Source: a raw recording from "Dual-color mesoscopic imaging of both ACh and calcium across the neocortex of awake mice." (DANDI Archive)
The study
The authors image acetylcholine (ACh) and calcium together over the dorsal neocortex of awake, head-fixed C57BL/6J mice on a wheel, and ask how ACh release varies over space and time and how it relates to behavioural state and cortical activity.

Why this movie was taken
It is one recording of many (spontaneous, grating or air-puff sessions), not chosen for what it shows. Viruses injected at birth express both sensors under the hsyn promoter. Left: ACh3.0 (extracellular ACh). Right: simultaneous jRCaMP1b (neuronal calcium). Both hemispheres, anterior up (view may be rotated or mirrored); midline and surroundings masked black. Widefield through the intact skull; no single cells. Brightness is haemodynamically corrected dF/F: ACh -0.9 to +1.4%, calcium -1.6 to +4.5%, so panels are not directly comparable. 200 frames, 0.3 s apart (three averaged), smoothed; 0 to 59.7 s of a longer session. Air puff to the back 14.9 to 15.1 s; locomotion scored 14.4 to 20.6 s, starting just before the puff. Pupil area, % of session median: 130 in the first 3 s, 332 to 483 from 3 to 24 s, 155 to 269 from 24 s. No scale; no added motion or bleaching correction.

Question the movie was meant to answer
Do ACh and calcium signals change around the air puff and locomotion, when, where, and do the two channels match?

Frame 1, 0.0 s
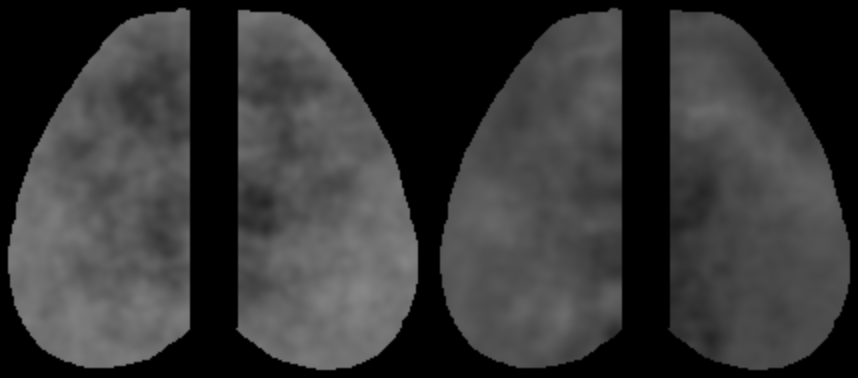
The dorsal neocortex here is two coupled systems: local neurons, whose summed calcium jRCaMP1b reports, and the cholinergic axons bathing them, whose release ACh3.0 reports. Those axons come mainly from the basal forebrain, with different cell groups supplying different cortical areas, so ACh can rise broadly or regionally. In other work, arousal and running raise cortical ACh, which acts through nicotinic and muscarinic receptors to shift cortex into a desynchronised, responsive state. The air puff will test this by adding a sudden somatosensory and alerting stimulus, although running is scored from just before it, so the two causes will be hard to separate.

For now the mouse is not running, and its pupil, at about 130% of the session median, suggests modest arousal. Cortex sits near its reference level in both channels, with no widespread activation. ACh is slightly lower in medial frontal and medial parietal-to-retrosplenial cortex than in lateral and posterior areas, roughly alike in both hemispheres. Calcium is also lowest along the posterior midline, more so in one hemisphere. The channels therefore overlap only partly: medial frontal cortex is low in ACh but not clearly in calcium. One frame cannot tell whether these patches are stable regional differences or passing fluctuations.

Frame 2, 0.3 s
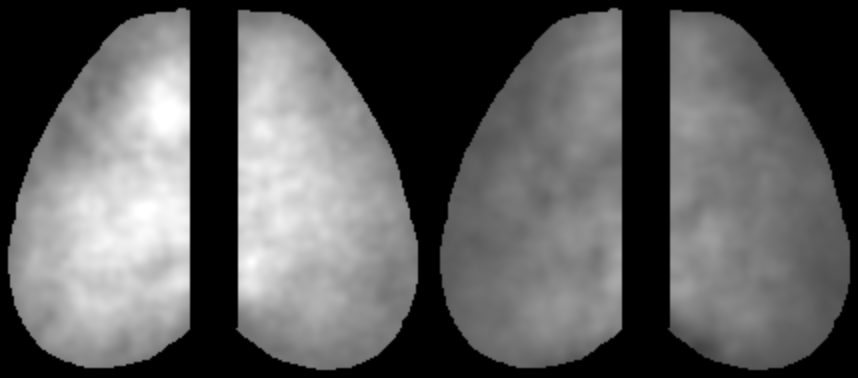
Acetylcholine appears to rise across much of the dorsal cortex within a single 0.3 s step, with no puff and no scored running. The ACh3.0 signal climbs by nearly 1% dF/F on average in both hemispheres. It is strongest in medial frontal cortex, especially on one side, and in medial parietal cortex, and weaker at the lateral edges and posterior pole. The medial areas that were lowest are now among the highest, so those patches were passing fluctuations rather than fixed regional differences.

jRCaMP1b rises in the same step and just as widely: by roughly 1.5 to 2% along medial cortex, about 1% in lateral frontal and somatosensory cortex, and little only at the far lateral edge. The channels therefore share a medial bias, but calcium lacks the intense frontal focus. A spontaneous burst of basal forebrain firing, perhaps with a brief arousal or small movement, could produce this. One step cannot exclude brain motion, residual blood signal or frame-to-frame flicker; because ACh3.0 unbinds relatively slowly, a real release should outlast one frame.

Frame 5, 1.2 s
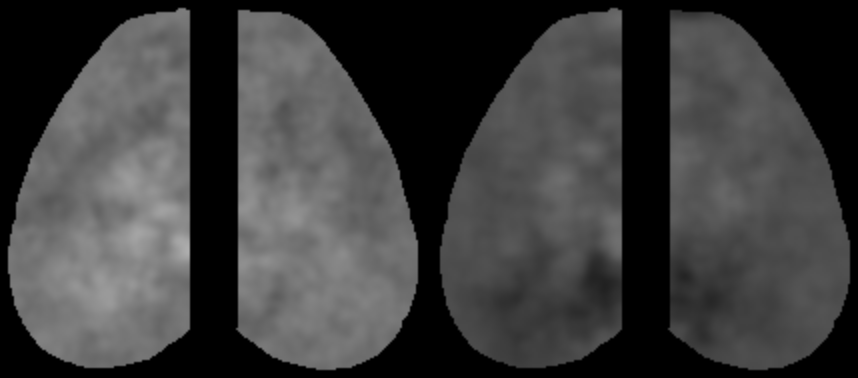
The acetylcholine rise was brief. It outlasts a single frame, which weakens the flicker explanation, then falls unevenly: a clear drop by 0.6 s, a smaller one by 0.9 s and a steep one by 1.2 s, leaving ACh3.0 near its reference level. The medial frontal focus fades most, while medial parietal cortex keeps a slight excess, more in one hemisphere. A short burst of cholinergic firing, followed by acetylcholinesterase clearance and sensor unbinding, would fit, although residual blood signal could contribute.

Calcium then separates from acetylcholine. A small jRCaMP1b dip beside the posterior midline appears in one hemisphere at 0.6 s, in both by 0.9 s, and by 1.2 s spreads laterally across posterior cortex, probably retrosplenial and medial visual areas. Neurons there probably quieten together, perhaps through shared thalamic or callosal input. ACh3.0 shows no matching trough, so local firing and cholinergic tone need not move together, although imperfect vascular correction near midline vessels could also contribute.

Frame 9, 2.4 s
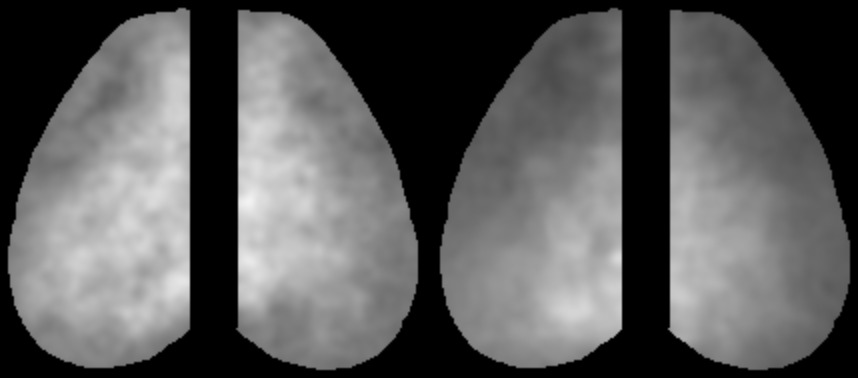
Both systems switch on together in the last 0.3 s, before any puff or scored running, probably marking the start of spontaneous arousal. Acetylcholine first keeps falling, to a low across medial cortex at 1.8 s, while the posterior calcium trough fades. jRCaMP1b edges up along the midline by 2.1 s, then both signals jump by 2.4 s, ACh3.0 by up to nearly 1% and calcium by roughly 2% dF/F medially.

Acetylcholine rises along medial cortex from frontal to parietal areas, reaching farther laterally in one hemisphere and rising less in lateral frontal cortex. Calcium rises most in medial parietal, retrosplenial and probably medial visual cortex, and by about half as much, near 1%, in medial frontal cortex. Basal forebrain and thalamic inputs may be recruited together, with acetylcholine spread evenly from front to back while summed firing is weighted toward posterior areas. Pupil area is far larger from 3 s, and in other work dilation lags cholinergic axon activity by about half a second [PMC5105162]. An unscored movement, or brain motion affecting both channels, remains possible.

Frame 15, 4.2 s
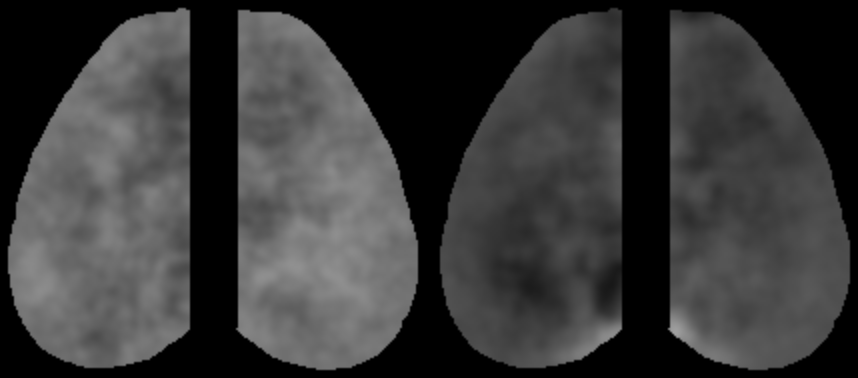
The arousal-like burst peaks and collapses within about a second. Acetylcholine tops out at 2.7 s, most strongly in paired medial frontal foci and parietal cortex, then falls to near reference by 3.6 to 4.2 s, lowest medially. Calcium peaks at the same time, holding its maximum through 2.7 to 3.0 s with no clear delay at this sampling. It reaches 3 to 4% dF/F in parietal and probable retrosplenial cortex on both sides, but in medial visual cortex it is far stronger in one hemisphere. Acetylcholine is more even, so broad cholinergic release probably accompanied a burst of firing that was lopsided only in visual areas.

Pupil area is above 330% from 3 s, supporting arousal, but acetylcholine does not stay high with it; it seems to mark the onset.

Calcium loses over a third of its rise by 3.3 s and most of it by 3.6 s, close to the sensor's half-decay of about 0.5 s in mouse visual cortex [PMC4846379], so the firing probably stopped abruptly. By 4.2 s the most active posterior region falls below its surroundings. Inhibition may follow the burst, but delayed, uncorrected blood volume or motion could also make this trough. The bright posterior midline rim, which fades more slowly, is probably vascular.

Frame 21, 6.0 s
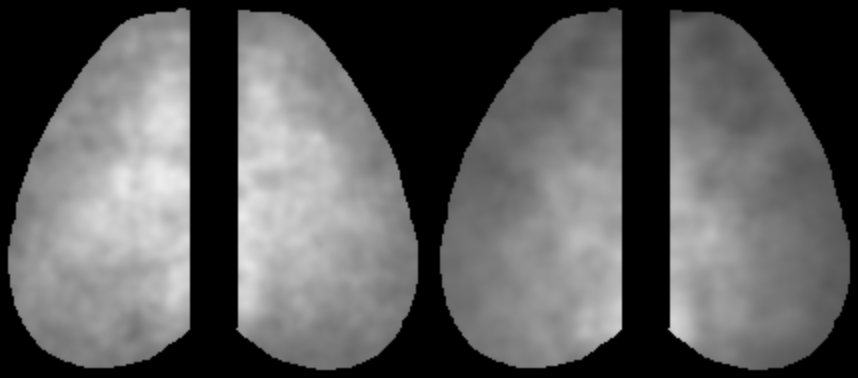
Cortex stays quiet for about 1.5 s, then acetylcholine and neuronal activity switch on together again, before any puff or scored running. Until 5.7 s, ACh3.0 hovers near reference, lowest in medial frontal and parietal cortex, while calcium stays low, with a recurring posterior trough in one hemisphere. By 6.0 s acetylcholine rises by nearly 1% dF/F from medial frontal to retrosplenial cortex on both sides, falling off laterally. Calcium rises by a little over 2% in medial parietal and probable retrosplenial cortex and by about 1% in frontal cortex, so frontal neurons join but less strongly. The calcium rise is more evenly bilateral than at 3.0 s.

Pupil area was already above 330%, so my idea that acetylcholine marks only arousal onset now looks too narrow; brief bursts, probably from basal forebrain cells, can recur within sustained arousal. The 0.3, 2.4 and 6.0 s rises all favour medial cortex, suggesting a recurring shared drive, although abrupt, same-frame jumps in both channels also keep small movements or residual blood signal possible.

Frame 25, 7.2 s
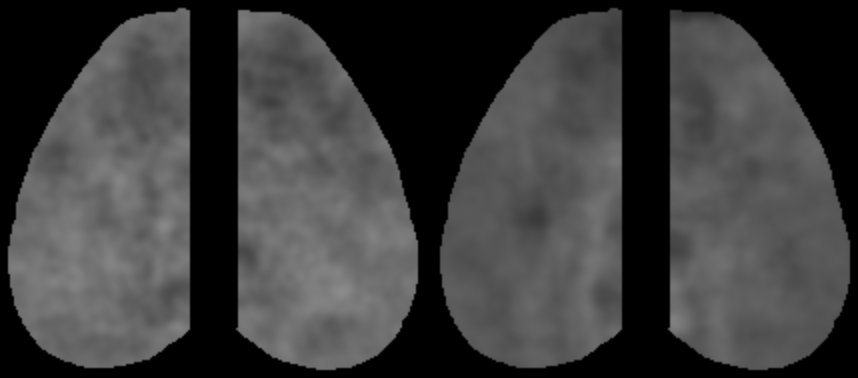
Acetylcholine outlasts the neuronal burst this time, then fades from front to back, still with no puff or scored running. Calcium falls first: medial parietal and probable retrosplenial activity has dropped clearly by 6.3 s and is mostly gone by 6.6 s. Medial frontal and posterior midline patches then dip below their surroundings, and calcium is nearly even by 7.2 s. ACh3.0 stays high at 6.3 s, with a bilateral focus in probable retrosplenial cortex. It then declines, medial frontal cortex first, while parietal and posterior cortex stay moderately raised until 6.9 s; by 7.2 s it is near reference.

Slow unbinding could prolong the acetylcholine signal, but uniform sensor decay would not favour one region, so release or clearance probably differs between areas. Both declines are fast for these sensors, so motion or residual blood signal may still contribute. With the pupil still wide, acetylcholine again returns to reference within sustained arousal.

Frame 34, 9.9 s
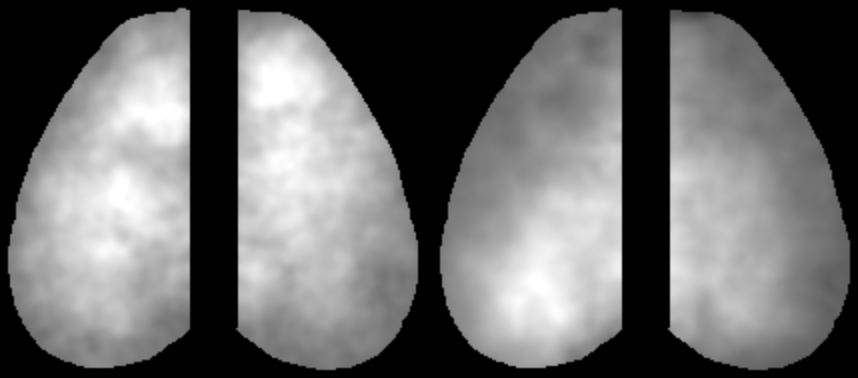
Acetylcholine now creeps upward for about a second between two shared steps, a modest separation of the two systems. Posterior midline calcium first dips, deepest at 8.1 s in probable retrosplenial cortex, while ACh3.0 is low in medial frontal cortex but not in parietal cortex. At 8.7 s both signals step up slightly together, ACh3.0 by about 0.2% and calcium by about 0.4% dF/F, most in retrosplenial cortex as its trough refills. Acetylcholine then climbs slowly, from about 0.2 to 0.4% by 9.6 s, while calcium wavers without a trend, so cholinergic tone can edge up without a matching increase in summed firing.

By 9.9 s both jump. Acetylcholine peaks in paired medial frontal foci and parietal cortex; calcium reaches 3 to 4% in parietal, retrosplenial and probable medial visual cortex, the visual part more strongly in one hemisphere. Basal forebrain firing may ramp up before a shared arousal burst. The gradual ramp is hard to explain by a brief movement, though slow residual blood signal could mimic it, and the final jump could still include motion. The puff and scored running remain over 4 s away.

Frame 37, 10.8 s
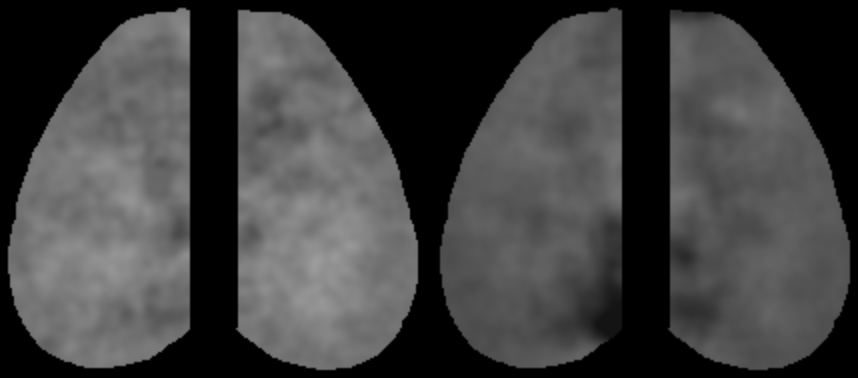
The shared burst ends in stages. Acetylcholine falls first, with ACh3.0's medial frontal foci losing most of their excess by 10.2 s, while posterior neurons stay strongly active. Calcium then drops by more than 1% dF/F by 10.5 s, when parietal and posterior acetylcholine is still moderately raised. By 10.8 s acetylcholine is near reference, lowest medially. As after 6.0 s, acetylcholine fades from front to back, again suggesting regional differences in release or clearance.

A calcium trough then opens at the posterior midline of the more active hemisphere, probably in retrosplenial cortex. It extends forward by 10.8 s, when smaller patches appear across the midline. Similar troughs followed earlier bursts by about 1 to 2 s, so local inhibition or withdrawn thalamic drive may quieten these cells. However, that delay also suits activity-evoked blood volume, and small ACh3.0 dips now lie beside the same midline, strengthening the case for imperfect vascular correction.

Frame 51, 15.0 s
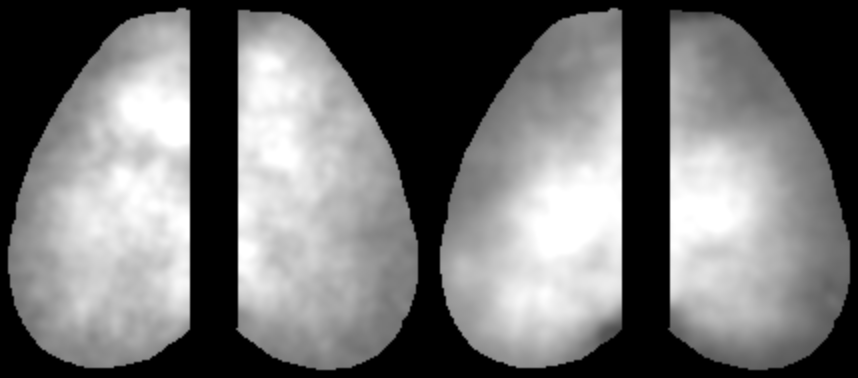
Both systems begin to rise as running starts, just before the puff, and then reach their broadest joint activation so far. Beforehand, the posterior calcium trough spreads laterally in one hemisphere by 11.4 s, with a shallower ACh3.0 dip beside the midline, which keeps residual blood signal possible; a small shared rise follows at 12.3 s, strongest in parietal to retrosplenial cortex. At 14.4 s, as scored running begins, calcium climbs by nearly 1% dF/F in parietal and retrosplenial cortex and acetylcholine by about 0.2%. By 14.7 s acetylcholine reaches about 0.7% in medial frontal cortex and calcium about 1.4% in parietal cortex. In another recording of this mouse with a puff at the same time but no running, neither signal had risen by this frame, so movement, or the arousal that starts it, probably recruits cortex first.

By 15.0 s, acetylcholine exceeds the display ceiling in medial frontal foci and is high through parietal cortex. Calcium also reaches its ceiling, mainly in parietal and probably trunk or hindlimb somatosensory cortex on both sides, extending into visual cortex, and is weaker in lateral frontal areas. This more anterior focus than at 9.9 s suits touch on the back, but also stepping. Basal forebrain release probably joins thalamic sensory drive. However, the puff began only about 0.1 s earlier, so running, startle or brain motion may contribute.

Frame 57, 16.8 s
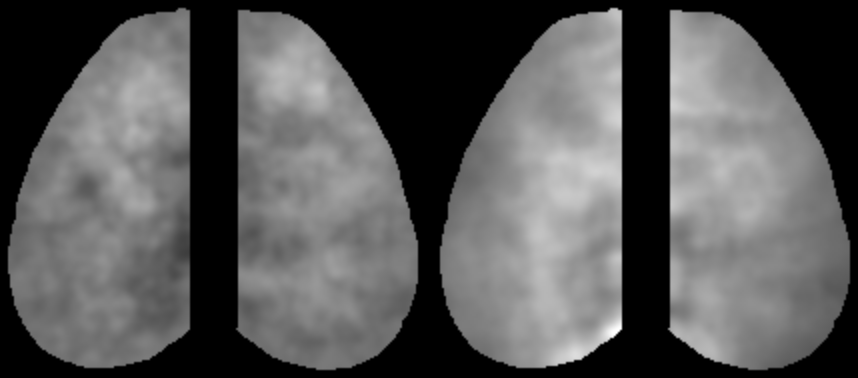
Neuronal activity outlasts the acetylcholine surge as running continues. Just after the puff, medial frontal acetylcholine begins to fall, while a focus in parietal or trunk/hindlimb somatosensory cortex strengthens in one hemisphere by 15.3 s, overlapping intense calcium activity. Touch-driven firing may promote local release, or basal forebrain cells supplying this region may fire later.

ACh3.0 then halves by 15.9 s and is near reference in parietal cortex by 16.8 s, slightly below it in probable retrosplenial cortex of one hemisphere. Frontal cortex keeps an excess of about 0.3 to 0.4% dF/F, so my front-to-back fading pattern is not general, and running may sustain frontal but not posterior acetylcholine. jRCaMP1b dims by 15.6 s, holds a bilateral plateau to about 16.2 s, then flattens, still about 1.7% up on average. In another recording of this mouse, a puff without running produced a similar joint onset, but calcium was back at reference within about 1 s. Stepping and its sensory feedback therefore probably sustain this plateau, which also lasts much longer than the sensor's half-decay of about 0.5 s [PMC4846379].

The posterior midline rim swings from low to high calcium signal, probably reflecting uncorrected blood-vessel changes or motion.

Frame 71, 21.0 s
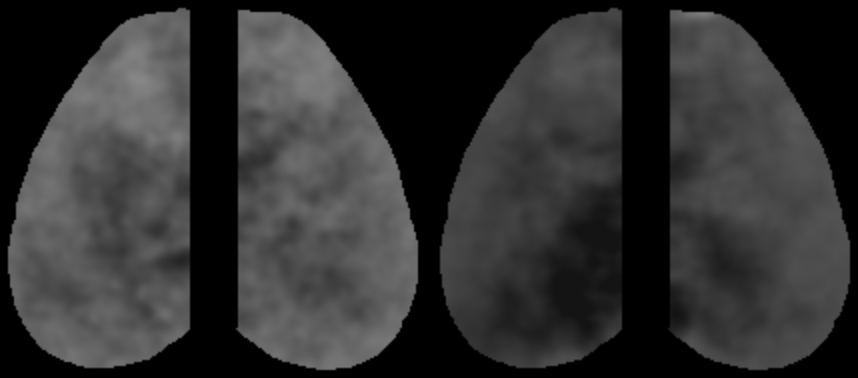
Neuronal activity waxes and wanes through the rest of the run, then falls below reference as running stops, while acetylcholine changes far less. Calcium falls almost to reference by 17.7 s, in mid-run, with a local trough at the posterior midline of one hemisphere. It rebuilds to about +2.5% dF/F by 18.9 s in medial parietal cortex, and about +2% in trunk/hindlimb somatosensory and medial visual cortex. ACh3.0 does not follow: medial frontal cortex keeps an excess of about 0.3% through the run, while parietal cortex stays near reference and lateral frontal and somatosensory patches dip slightly as calcium recovers. In other work cholinergic axons in visual and auditory cortex stay active throughout walking [PMC5105162]; here only the frontal signal resembles that. Changes in stepping or sensory feedback probably drive these neurons without matching cholinergic release.

Calcium is near reference by 20.4 s, just before scored running ends at 20.6 s, but the 17.7 s low shows that running does not hold it up continuously. At 21.0 s it briefly reaches the display floor in probable retrosplenial and medial visual cortex, mostly in one hemisphere. Acetylcholine sinks modestly in parietal cortex, frontal cortex least, although the pupil remains wide. Withdrawn drive or inhibition could quieten these cells, but this trough's familiar site and partial ACh3.0 match keep delayed blood volume likely.

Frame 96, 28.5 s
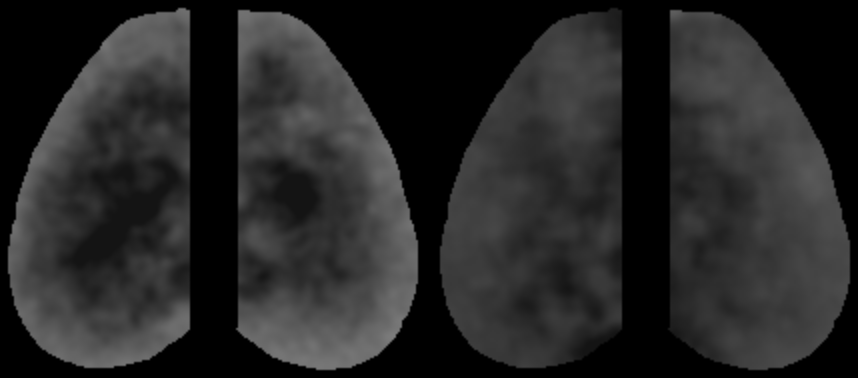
Both systems sink below reference after the run, but their fluctuations there are largely independent. ACh3.0 falls across parietal and probable trunk/hindlimb somatosensory cortex by 23.4 s, recovers almost to reference by 24.3 s, and drops to its lowest at 25.5 s, reaching the display floor over much of central cortex, more in one hemisphere. It stays low to 26.4 s, nearly recovers by 27.6 s, and reaches the floor again on both sides by 28.5 s, extending into medial frontal cortex. Lateral and posterior edges change little. Basal forebrain cells supplying central cortex probably pause intermittently as arousal wanes; the pupil narrows from 24 s, although the first deep dip precedes this.

Neurons quieten too. After a brief rebound at 21.3 s, the posterior calcium trough returns to the floor by 22.2 s and broadens, so that parietal and retrosplenial calcium sits about 1% dF/F below reference for most of this period. Single waves do not match: calcium is relatively high at 25.5 s, when ACh3.0 is lowest, and deepest at 27.6 s, when acetylcholine has nearly recovered. A shared loss of arousal probably lowers both, while separate inputs shape each wave. Slow residual blood signal could lower both baselines, but explains the mismatched waves less easily.

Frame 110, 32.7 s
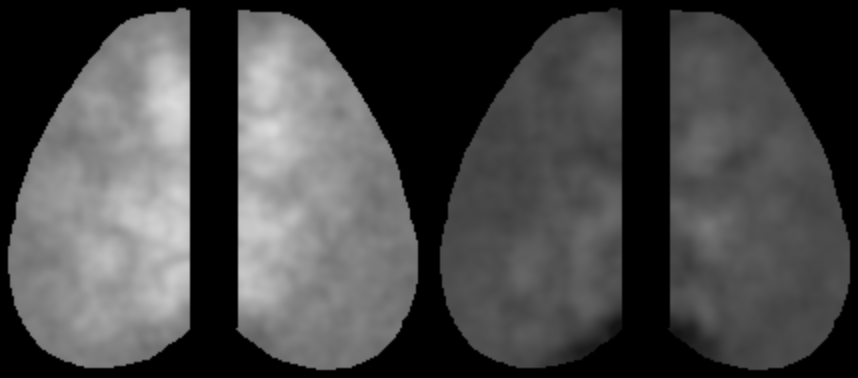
Acetylcholine tone rebounds sharply, again with no puff or scored running, and neurons step up with it only modestly. First both systems stay depressed but wander independently: as ACh3.0 partly recovers by 29.1 s, calcium falls to the display floor in probable retrosplenial cortex on both sides, lifts only partly by 30.0 s and sinks again at 30.3 s. Acetylcholine dips once more by 31.2 s in medial frontal and somatosensory cortex, more shallowly than at 28.5 s, and recovers only partly by 32.1 s.

By 32.7 s ACh3.0 has jumped, by about 1% dF/F in medial frontal cortex and 0.5 to 0.7% from parietal to retrosplenial cortex, on both sides. Calcium rises in the same frame, by about 0.9% in parietal and 0.6% in retrosplenial and medial frontal cortex, but from so low a level that it only reaches reference. This is far less calcium per unit of acetylcholine signal than at 2.4 or 9.9 s. Basal forebrain cells probably resume firing together after a pause, perhaps in a brief arousal that recruits cortex weakly. The shared, abrupt step keeps motion or residual blood signal possible.

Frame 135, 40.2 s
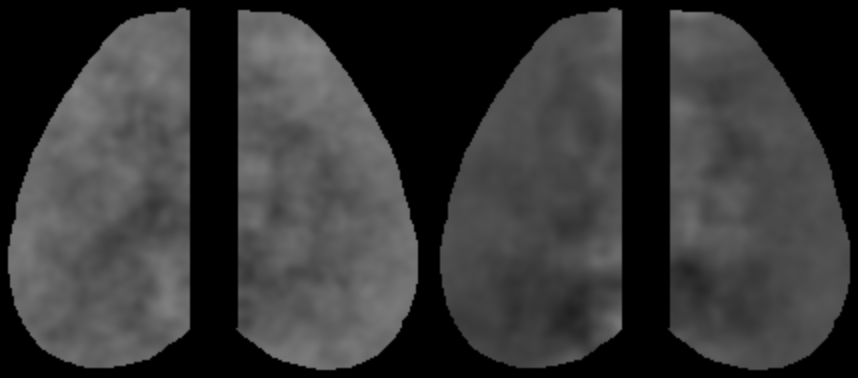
Acetylcholine shifts from a broad medial rise to a sustained frontal pattern, and neurons join in two brief episodes. The 32.7 s rise fades by 33.9 s, when ACh3.0 is near or below reference in parietal and probable somatosensory cortex. By 35.1 s, frontal foci reach about +1% dF/F on both sides; at 36.6 s they lie farther laterally, probably over secondary motor cortex, and frontal ACh3.0 remains raised at 37.8 s. Different basal forebrain groups may take turns, so the medial bias I treated as one recurring shared drive is not the only mode. An unscored facial or limb movement could recruit the frontal group.

Calcium rises broadly with this shift, by about 1% to a peak at 35.4 s that includes lateral frontal cortex, then lingers in retrosplenial cortex at 36.0 s. By 37.2 s it is below reference while frontal acetylcholine persists, so the neuronal response is shorter. At 38.1 s a second joint burst appears: ACh3.0 reaches about 0.8 to 1% in parietal and retrosplenial cortex as calcium reaches about 1.5% there. Calcium is back near reference one frame later, while acetylcholine fades over about a second, leaving a small retrosplenial focus in one hemisphere at 39.0 s.

By 40.2 s acetylcholine sinks modestly across medial and parietal cortex, and posterior calcium troughs return on both sides, so shared blood volume remains plausible there.

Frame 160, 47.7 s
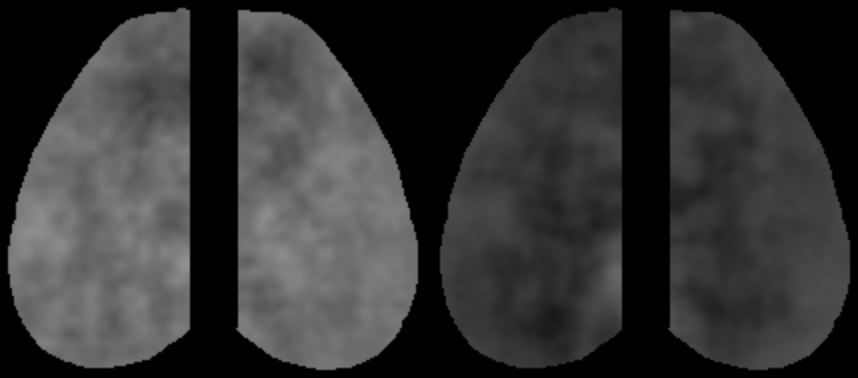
Cortical neurons quieten more widely, in two slow waves separated by a brief joint rise, without the puff or scored running. From 41.4 s calcium sinks beyond the familiar posterior site into frontal cortex, and by 43.8 s jRCaMP1b is about 1% dF/F below reference in medial parietal and retrosplenial cortex on both sides. It refills by 45.3 s, with a faint frontal excess mainly in one hemisphere. At 45.6 s both systems step up, acetylcholine by about 0.5% in parietal and retrosplenial cortex and calcium by 0.5 to 1%, and the rise is gone by 46.2 s. Calcium is then broadly low again by 47.7 s.

Acetylcholine follows these waves only weakly. ACh3.0 stays near reference while calcium first sinks, even rising slightly at 42.9 s, and drops by only about 0.2% near 43.8 s and again at 47.1 s. At 47.7 s it is near reference in parietal and posterior cortex and low in medial frontal cortex, roughly reversing the 35 to 38 s frontal pattern.

Weaker thalamic or recurrent drive during quiet wakefulness probably lowers firing, with low cholinergic tone not required. Residual blood volume could contribute where both channels dip together, but explains the calcium-only periods less easily.

